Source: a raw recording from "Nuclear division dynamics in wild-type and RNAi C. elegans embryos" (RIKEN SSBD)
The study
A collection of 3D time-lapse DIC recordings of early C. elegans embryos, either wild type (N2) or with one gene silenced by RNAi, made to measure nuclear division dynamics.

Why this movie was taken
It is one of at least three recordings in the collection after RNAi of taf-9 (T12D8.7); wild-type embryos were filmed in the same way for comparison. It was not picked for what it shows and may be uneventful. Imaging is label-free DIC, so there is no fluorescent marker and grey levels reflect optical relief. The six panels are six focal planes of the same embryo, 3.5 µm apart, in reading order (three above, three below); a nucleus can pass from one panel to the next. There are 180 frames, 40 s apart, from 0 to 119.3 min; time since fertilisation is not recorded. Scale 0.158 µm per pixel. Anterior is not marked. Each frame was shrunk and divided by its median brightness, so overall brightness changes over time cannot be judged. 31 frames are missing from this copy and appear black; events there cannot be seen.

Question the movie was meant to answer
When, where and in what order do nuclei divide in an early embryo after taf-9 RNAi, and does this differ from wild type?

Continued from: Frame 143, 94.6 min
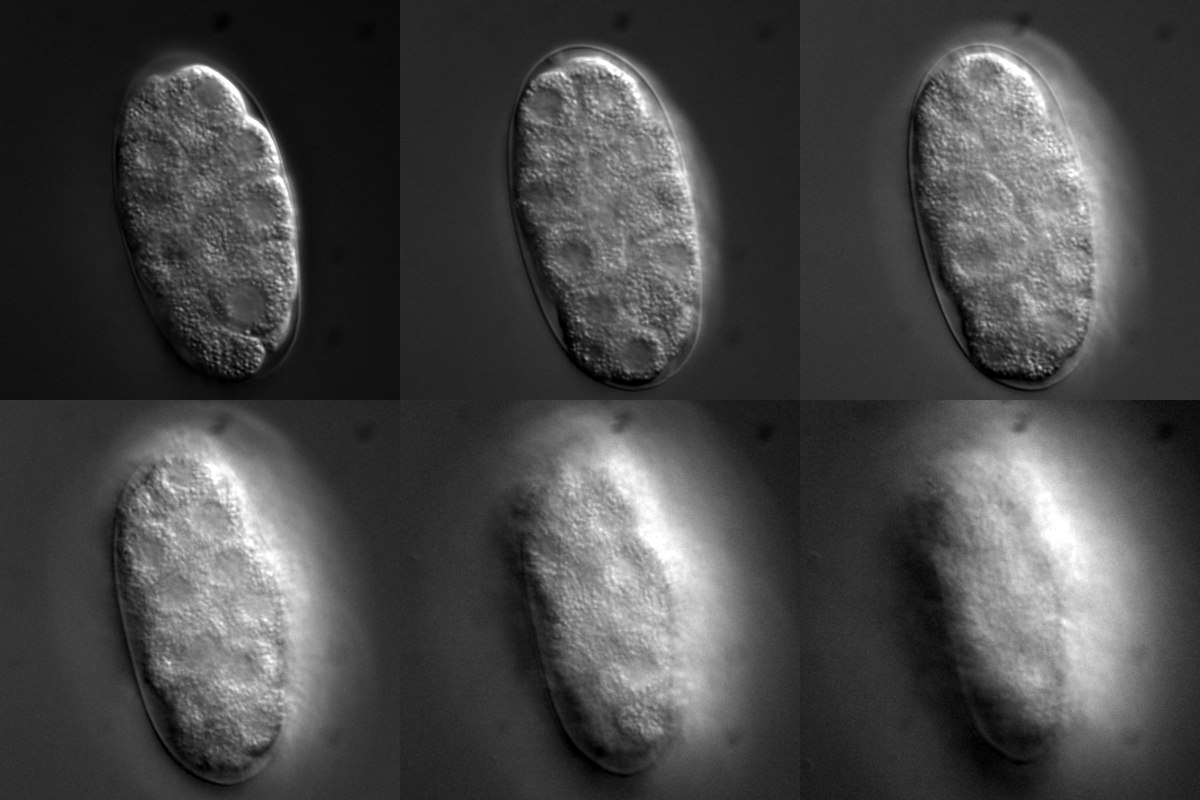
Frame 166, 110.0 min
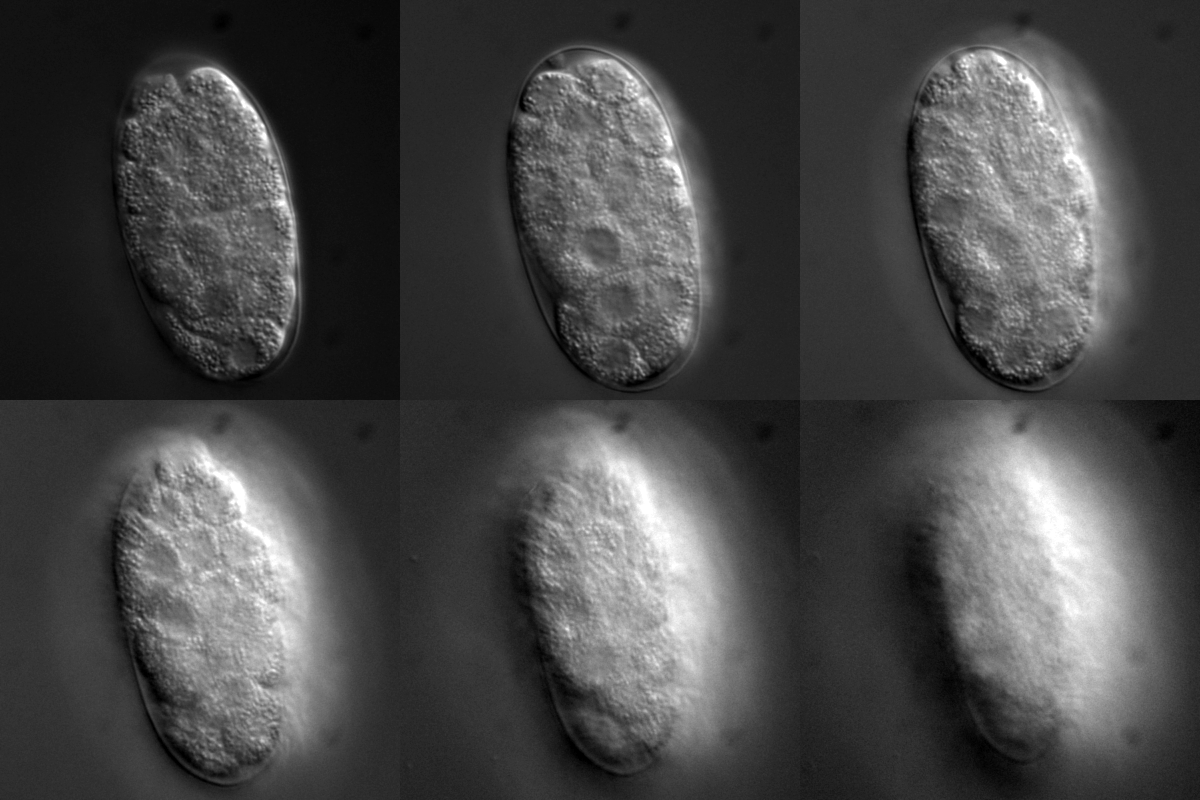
The AB lineage has grown through another interphase and is now dividing again, probably from sixteen cells toward thirty-two. Its nuclei stay large and sharp through about 105 min. Most shallow and anterior ones are lost in granular haze between 106.0 and 108.6 min, and small lobes separated by new clefts appear at the anterior end by 110.0 min. Envelope breakdown therefore comes about 29 min after the last, against 20 min before. Wild-type AB cells take about 28 min at this stage (PMC4152275), so this is not a delay.

The central nucleus and the one just posterior to it are Ea's and Ep's, as far as they can be followed from E's division. Both remain round and crisp at 110.0 min, about 43 min after E entered mitosis. Wild-type Ea and Ep divide about 42 min after E (PMC4152275), so the zygotically controlled gut pause is present and is reaching or passing its usual length. This argues against strong loss of gut-specific transcription. Both nuclei now lie deeper from the ventral shell than at 82 min, which supports internalization, though a covering layer of cells is not resolved.

Some deep mid-ventral nuclei, probably MS granddaughters, also outlast the AB round. A C daughter's large shallow nucleus is lost between 98.6 and 99.3 min and a smaller one soon appears there, so it has probably divided, about 28 min after C. P4 and D keep intact nuclei at the pole.

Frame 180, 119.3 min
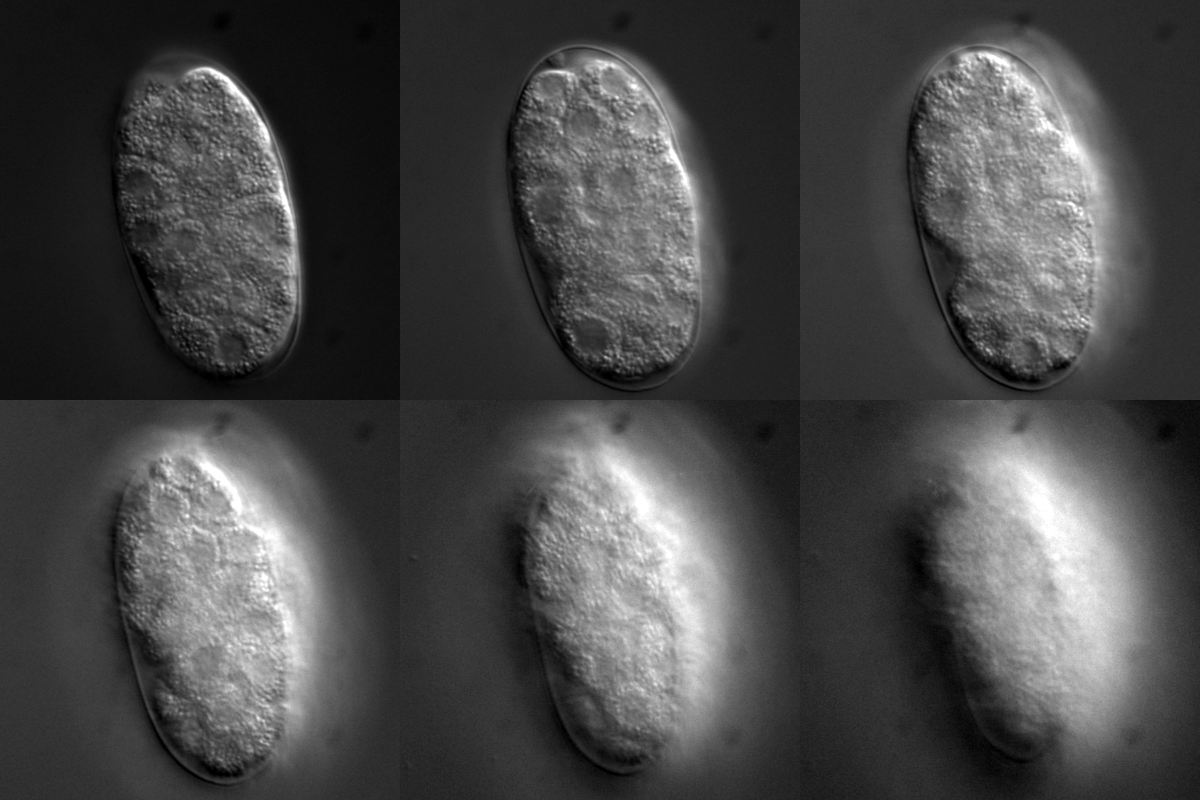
The AB cells have finished their round, probably reaching thirty-two, and the long pause in the gut precursors is ending. Small nuclei are visible in the anterior AB cells by 111.3 min, then become round and distinct by 116.0–119.3 min as envelopes re-form and import resumes.

Ea's nucleus, the central one, stays round through 115.3 min, turns angular and hazy at 116.0–116.7 min and is gone by 117.3 min. Ep's, just posterior, is still visible at 117.3 min but is replaced by an elongated clearing by 118.7 min. The two sisters therefore enter mitosis within about 1–2 min of each other, about 50 min after E. Cytokinesis is not yet evident.

Wild-type Ea and Ep cycles last 42 ± 2 min, and they divide about 19 min after the MS daughters (PMC4152275); here that gap is about 28 min. MS-daughter and AB timings in this embryo match those wild-type values, so the extra time looks specific to the gut pair. Losing gut fate or WEE-1.1 would shorten this cycle, so this is not the simple effect expected from failed gut-specific transcription. It could be a selective delay after taf-9 RNAi, but one embryo without a measured control cannot show that.

Nuclei at the posterior pole, including one that is probably P4's or D's, remain intact. The indentation on the posterior ventral flank deepens, through gastrulation or rounding of neighbouring cells.

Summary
A *C. elegans* embryo turns early polarity into unequal cells with separate division clocks, run at first by maternal products. The zygote showed pseudocleavage at 0 min, its pronuclei met at 7.3 min, and it had divided into a larger AB and smaller P1 by 18.7 min. AB entered mitosis at about 26 min and P1 about 2 min later, with P1 dividing unequally around 31 min.

ABa and ABp lost their nuclear envelopes at about 40–42 min, EMS by 45.3 min and P2 at 48–49 min, giving about eight cells by 53 min. Further AB rounds began near 58–59, 78–79 and 106–108 min. MS followed at about 65 min, E at 67 min, C at 71 min, P3 at about 77 min and the MS daughters at 88–89 min. The gut precursors Ea and Ep, followed from E's division, kept intact nuclei through the last AB round and entered mitosis at about 116–118 min.

Between divisions, nuclei regrew, probably by import, and cells flattened together, probably through adhesion and falling cortical tension.

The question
Mostly, for this one embryo. The order of entry into mitosis was zygote, AB, P1, ABa/ABp together, EMS, P2, AB daughters, MS, E, C, P3 with the next AB round, MS daughters, a C daughter, the last AB round, then Ea and Ep. This matches wild type as known from other work. AB divided obliquely, EMS and E lengthwise, and P1, P2 and P3 in the posterior (18.7, 29.3–31.3, 45.3–53.3 and 57.3–84.6 min).

Order, polarity and early timing show no taf-9 defect. One interval stands out: Ea and Ep took about 50 min, against 42 ± 2 min in published wild-type embryos (PMC4152275), although this embryo's MS-daughter and sixteen-AB cycles match that study. Without a measured control or a check of knockdown, this is a candidate effect only. Six planes cover 17.5 µm of an embryo about 29 µm wide and some frames are missing, so several ABp and C descendants could not be followed.

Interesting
1. AB-lineage cycles lengthened stepwise, at about 15, 17–18, 20 and 29 min between envelope breakdowns. In wild type, AB cycle length rises as cell volume falls (PMC4309120), and the last value matches the published 28 min (PMC4152275), so this is probably normal size- or dilution-linked timing. I am fairly sure of the trend. Lineage tracing with histone-GFP in control and taf-9 embryos, with measured cell volumes, would test it.

2. The embryo shifted abruptly in depth at 42.7–43.3 min, as ABa's spindle probably elongated. Confined spindles or chiral cortical flows may have rolled it. The movement is clear, its cause is not. Imaging myosin and spindles in uncompressed embryos, or after perturbing chiral flow, could separate these.

3. Ea and Ep entered mitosis almost together but about 28 min after the MS daughters, where wild type takes about 19 min (PMC4152275). Reduced TAF-9 could slow production of a mitotic activator, or this embryo's gut pair may simply have been slow; loss of gut fate would instead shorten the pause. I am fairly confident of the timing, not of the cause. Timing Ea and Ep against MSa and MSp in several control and taf-9 embryos, with end-1 and wee-1.1 reporters and a membrane marker, would separate these and show whether the cells internalize before dividing.

